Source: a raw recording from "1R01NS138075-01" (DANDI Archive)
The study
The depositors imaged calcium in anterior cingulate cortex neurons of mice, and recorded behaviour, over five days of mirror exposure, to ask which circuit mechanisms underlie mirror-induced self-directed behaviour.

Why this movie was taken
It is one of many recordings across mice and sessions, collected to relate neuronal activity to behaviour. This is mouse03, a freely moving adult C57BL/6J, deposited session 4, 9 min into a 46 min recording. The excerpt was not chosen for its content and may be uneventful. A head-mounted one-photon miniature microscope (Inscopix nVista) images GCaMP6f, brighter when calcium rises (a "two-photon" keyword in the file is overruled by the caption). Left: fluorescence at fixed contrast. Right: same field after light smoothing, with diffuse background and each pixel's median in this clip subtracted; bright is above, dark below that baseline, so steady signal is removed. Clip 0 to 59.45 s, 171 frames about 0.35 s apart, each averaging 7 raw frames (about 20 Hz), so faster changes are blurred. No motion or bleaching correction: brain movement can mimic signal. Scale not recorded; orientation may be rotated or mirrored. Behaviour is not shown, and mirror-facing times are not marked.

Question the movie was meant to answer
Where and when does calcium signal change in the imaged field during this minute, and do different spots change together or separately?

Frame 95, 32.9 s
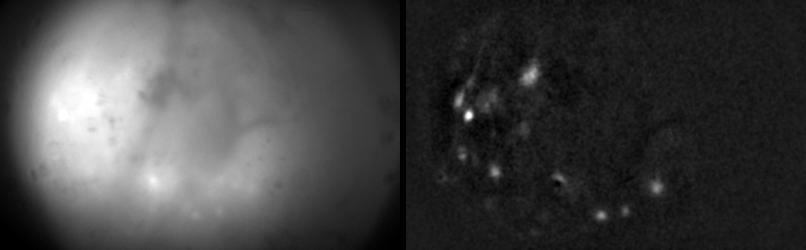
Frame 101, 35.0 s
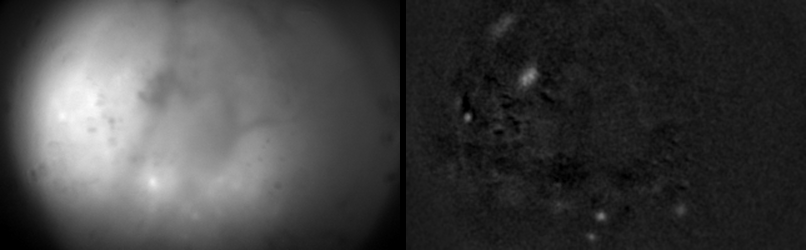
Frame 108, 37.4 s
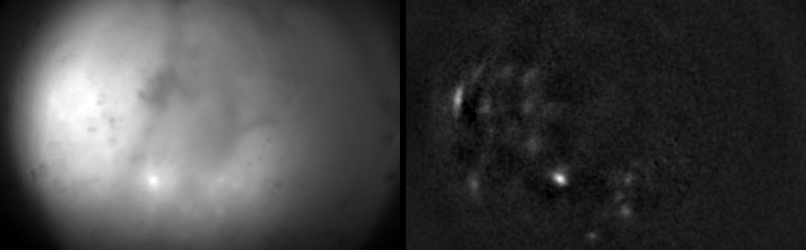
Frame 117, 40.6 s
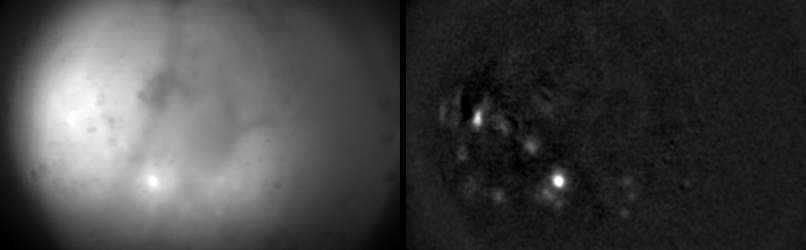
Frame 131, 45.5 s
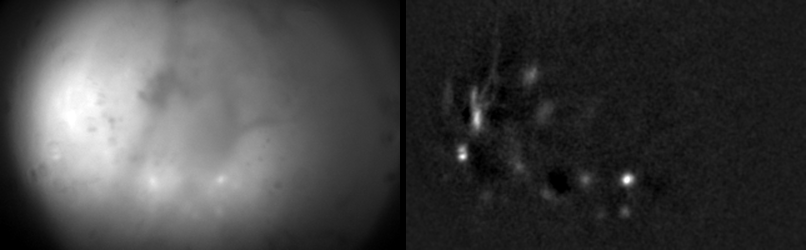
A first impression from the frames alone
Several parallel processes and their end spots light together for under a second. Seen: at 38.5-39.2 s at least four thin lines, several starting at a compact spot, brighten together and fade. The soma between the flank and the large soma and a cell farther along are bright at the same moment. Known: calcium can fill apical dendrites during bursts or dendritic spikes. Inference: this may be a brief shared event in the dendrites of neighbouring pyramidal cells, the nearest thing to a local group event in a minute of mostly staggered activity. The summary's site count may miss it because lines are not somata. A brief axial shift bringing processes into focus is the main rival.

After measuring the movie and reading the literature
Streaks light in staggered overlap, not together
Several streak-like bright structures on one side of the image do glow during the same second, but the eight measured sources switch on one after another over about 1.4 seconds, most streaks point the way this view stretches cells near its edge, and a shared dendrite event is not shown.

What is missing comes first. The chance test for a shared event misses small groups: injected events were detected in 7% of runs for 6 of 30 sites, 47% for 8 and 80% for 10. A weak shared drive therefore cannot be excluded, and behaviour and raw 20 Hz traces were not available.

What is seen: on one flank of this anterior cingulate field, thin streaks and compact spots glow within the same second near 38.5-39.2 s, far above noise (spots z 16-17, a soma z 23), with almost no sideways motion. The eight sources measured do not start together. Half-rises run from 36.9 s (spot B) to 38.3 s (E), a 1.44 s spread with errors below 0.2 frame. Three of the eight lie within 0.14 s of one another, and four peak on f112, so part of the group is close in time. A and the soma each last about 2 s at half height; the sub-second look is their overlap.

Does overlap exceed chance? p runs from 0.002 to 1.0 with how sites are chosen and merged. Several variants make f112 the extreme flank frame, which goes against my reading. Outside the event A, E and the soma are nearly uncorrelated pairwise except A-E (0.32), while B, C and D share 0.20-0.44.

The parallel look has a simpler candidate. Five of six flank blobs lie within 12 degrees of the tangent to the field centre; elongation grows off centre here, and the tangential pattern recurs in 4 of 5 other movies, including two other mice, but not the fifth. Astigmatism of GRIN lenses is known. That it is the cause here is inferred, since the lens is not recorded. It does not explain the long tracks through E and D, which may be real processes. E's spot and line fire together twice (r 0.67 without the event), as known within one neuron; the A line does not follow its spot.

Processing: averaging 7 raw frames hides order below 0.35 s but cannot create a 1.4 s spread. Background subtraction makes dark halos and leaves some common glow (left background +2.7%). The median baseline and one-minute excerpt make a single coincidence look special. A focus shift is disfavoured, not excluded: vessel contrast follows brightness (r 0.92), yet a +2.8 SD residual remains.

The record and searches report nothing on this. A synchronous dendritic event is not supported.

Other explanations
1. Weak shared drive to neighbouring cells over about 1.5 s. For: f112 is the extreme flank frame in several tests; 4 sources peak there; the background rises. Against: onset spread 1.44 s; p runs from 0.002 to 0.85 with site choice; low mutual correlation of A, E and soma elsewhere. Not excluded, because the test has low power. About 20%.

2. Synchronous dendritic event (first reader). For: the E spot and E line act as one cell; E and D seed maps show long tracks off the circular direction. Against: onsets staggered; somata active too; A line does not follow its spot; 1 of 3 spot-line pairs firmly supported. About 5%.

3. Axial shift. For: +8% vessel contrast, residual up to +2.8 SD. Against: contrast follows fluorescence (r 0.92); sideways shift near zero; sources rise at different times and decay over seconds; the brightening is mainly on the flank side (left +2.7%, right and bottom +0.9%). About 5%.

4. Neuropil or scattered light adding common brightness. Left/mid background up 2.6-2.7% at f112. Contributes, but cannot make spots peak on different frames. About 8% as main cause.

5. Lamp flicker or clipping. Flicker would scale the whole field; it did not. E and D reach 255, so their heights are underestimated and the D time course may be slightly flattened. Under 2%.

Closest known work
PMC6974354 (passages read), nearest for the biology: soma, trunk and tuft calcium within one V1 layer 5 neuron is highly correlated (sibling tuft branches r 0.92). Same: E spot and E line rise together. Differs: two-photon, V1, single neurons; no test of synchrony between neighbours.

PMC10838304 (passages read), nearest for the optics: GRIN astigmatism grows quadratically with field position, with separate tangential and sagittal foci. Same: elongation grows off centre along the tangential axis. Differs: two-photon and correction optics.

PMC12048154 (passages read): strong astigmatism and distorted PSF laterally; processes seen only near the field centre without correction. Two-photon, other regions.

PMC11677229 (passages read): layer 5 tuft events in learning; different question.

PMC12318034 (abstract only): dendrites resolved in retrosplenial cortex by a two-photon miniscope.

Left as new: nothing established; only an untested possible weak local recruitment in one clip.

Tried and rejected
- Vessel contrast first looked like a focus change (+8%), then proved to follow background brightness (r 0.92); a +2.8 SD residual remains.
- Synchrony tests: unmerged flank p 0.01 or 0.65; whole field merged 0.12-0.27; flank merged on all frames, mean z 0.045, 0.10, 1.0 and counts 0.07-1.0; merged on event-free frames, mean z 0.0025, 0.012, 0.12 and counts 0.002-0.85; second detector 0.35-0.36. Low values partly reflect one cell counted several times or merging that leaves the event out.
- My earlier use of that null as evidence of absence is withdrawn: power is 7% for 6 of 30 and 47% for 8 of 30.
- Up/down asymmetry of streaks was null (-0.003 +- 0.016). Injected one-sided tails were seen only when in all sites (0.15 +- 0.03), not in a quarter (0.029 +- 0.019). It rules out tails on all sites, not a minority.
- Ridge count: f112 has 12, f93 has 14; not unique.
- Greedy ridge tracing is biased upward and not relied on.

